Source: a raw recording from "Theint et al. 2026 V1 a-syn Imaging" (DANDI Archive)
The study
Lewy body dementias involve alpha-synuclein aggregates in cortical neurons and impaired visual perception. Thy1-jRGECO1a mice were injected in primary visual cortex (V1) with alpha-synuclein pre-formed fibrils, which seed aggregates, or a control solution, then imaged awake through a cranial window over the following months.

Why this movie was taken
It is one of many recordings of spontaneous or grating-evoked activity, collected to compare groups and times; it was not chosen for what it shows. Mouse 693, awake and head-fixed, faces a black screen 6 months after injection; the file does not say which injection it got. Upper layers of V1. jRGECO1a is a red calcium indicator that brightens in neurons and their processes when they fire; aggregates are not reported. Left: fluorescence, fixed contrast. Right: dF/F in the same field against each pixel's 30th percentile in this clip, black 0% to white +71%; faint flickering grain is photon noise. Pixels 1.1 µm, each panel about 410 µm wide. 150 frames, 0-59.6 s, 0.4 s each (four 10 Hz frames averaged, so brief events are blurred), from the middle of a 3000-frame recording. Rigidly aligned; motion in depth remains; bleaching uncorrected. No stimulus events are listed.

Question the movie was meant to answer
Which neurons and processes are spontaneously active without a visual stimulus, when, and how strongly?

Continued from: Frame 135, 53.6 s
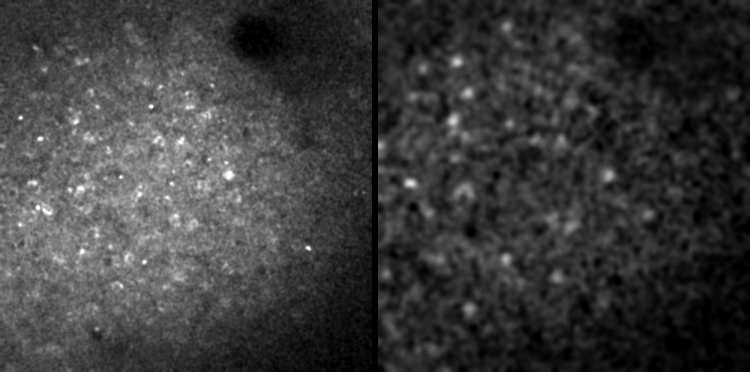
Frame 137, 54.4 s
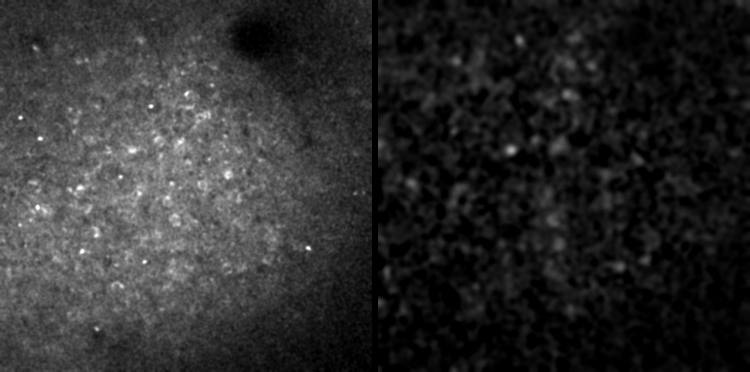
V1's broad recovery is short-lived: neuropil falls from about 10% at 53.6 s to 7% at 54.0 s and under 4% by 54.4 s, and most active cells lose much of their signal. The small left-hand structure and the soma right of centre decline in steps but remain faintly raised, so both probably fired a little longer than the rest. Rings fade with the neuropil while the fixed puncta do not, so falling calcium explains the change without a depth shift.

At upper left, the strongest signal moves about 12 µm between 53.6 and 54.0 s, into what had been its weaker tail, then falls by about two thirds. The neighbouring spots do not move with it, so adjacent structures taking turns is likelier than tissue movement.

A central ring-shaped soma stands out at 54.0 s and stays faintly raised at 54.4 s, perhaps after a brief burst. A compact structure above and to its left then becomes the strongest signal against the dim field. It could be firing, and it brightens in resting fluorescence as an active cell would, but a single frame cannot exclude entry into focus.

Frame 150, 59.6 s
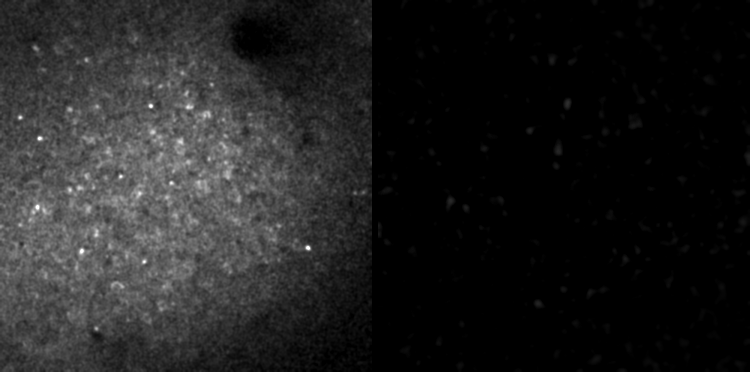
V1 stays sparsely active, rises once more, then ends the clip with almost no signal above baseline. The compact structure at 54.4 s has lost its signal by 55.2 s, as a brief burst would. A lower-right cell peaks at 54.8 s and stays raised until 56.8 s, returning weakly at 58.0 s. Its persistence for over 2 s, with neuropil mostly low, favours repeated spiking. The small left-hand structure remains raised from 55.6 s and peaks at 57.2 s.

The strongest event comes at 57.2-57.6 s, as neuropil rises to about 8%: the upper-central neuron of 34.4 s passes the dF/F scale, and an upper-left cell about 110 µm away joins it at 57.6 s. The upper-central cell is still raised at 58.0 s, when another upper-left spot passes the scale and two more upper-central cells appear. Local shared input could explain this cluster.

Neuropil drops to baseline at 58.4 s, yet a central neuron that rose at 58.0 s peaks then, remains the strongest at 58.8 s and is nearly gone by 59.2 s, a late burst followed by clearance. The soma right of centre and many rings fade. Puncta dim slightly at 58.8 s, so focus may deepen that moment, but they have recovered by 59.6 s while the field stays dark, so this final silence is mostly real.

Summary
Upper-layer V1 neurons keep firing without a stimulus, known from other work to be driven by recurrent, thalamic and arousal-related input. Spikes admit calcium, jRGECO1a brightens, and clearance dims it again, with half-decays of about 0.11-0.18 s reported for Thy1-jRGECO1a somata (PMC6181368). Here a few neurons were active at a time, and the active set kept changing. Probable bursts came from two neurons right of centre (0.4 s), a lower-right neuron (21.6-22.0 s), lower-left neighbours in turn (24.4-24.8 s) and two upper-central neurons together (34.4-34.8 s). Longer bouts appeared in a lower-left neuron (27.2-29.6 s and 43.2-48.8 s), a left-hand one (30.0-33.6 s) and a central one (30.0-31.6 s, and repeatedly from 44.8 to 50.8 s). Some cells recurred together: a right-margin pair (14.0, 18.0 s), an upper-central pair (8.0, 34.4 s) and a larger upper-central group (40.4-40.8, 42.8 s). Neuropil swung between baseline and about 11% dF/F, often within 0.4 s, and the clip ended almost silent. Fixed bright puncta did not follow these swings, so they are probably real changes in axonal and dendritic calcium. Focus drifted more slowly, mainly around 22-30 and 43-50 s.

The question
Partly. The movie shows that sparse, scattered cells are active, mostly for 0.4-2 s and occasionally for 3-5 s, with the strongest exceeding +71% dF/F. The best cases are at 0.4, 21.6-22.0, 24.4-24.8, 30.0-33.6, 34.4 and 43.2-50.8 s. The neuropil as a whole is also intermittently active. Individual processes are poorly resolved; the left-hand chain (36.8 s) and tail (50.0 s) are only candidates. Slow focus drift, 0.4 s averaging, scale clipping and baselines taken from the clip itself prevent spike counts or true peak strengths. With unknown injection and invisible aggregates, nothing here bears on alpha-synuclein.

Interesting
1. The lower-left neuron stayed raised for over 5 s (43.2-48.8 s), with a dip at 47.6 s, while its neighbours fired out of step. It was best seen when focus had drifted to one particular plane, but in that plane it also went dark (26.4 s), so firing sets its brightness. Sustained spiking is likely; impaired clearance is less so, since its signal halved within 0.4 s at other times. Test with targeted electrical recording and volumetric imaging, comparing decay times across injection groups.

2. Neuropil rose and collapsed within 0.4-0.8 s across the field while fixed puncta held steady, and other recordings in the dataset swing similarly. Coherent neuropil activity is known in V1 (PMC5519560). Shared input or arousal is the likely cause; body movement was not recorded. Test with pupil and locomotion recording and a calcium-insensitive label.

3. Many bright puncta remained in place from 0 to 59.6 s and ignored the neuropil's swings. Lysosomal indicator, reported as non-responsive in jRGECO1a neurons (PMC4846379), is the likely source but is unproven here; its effect on firing is unknown. Test with LAMP1 staining of the same tissue and compare with control-injected mice.

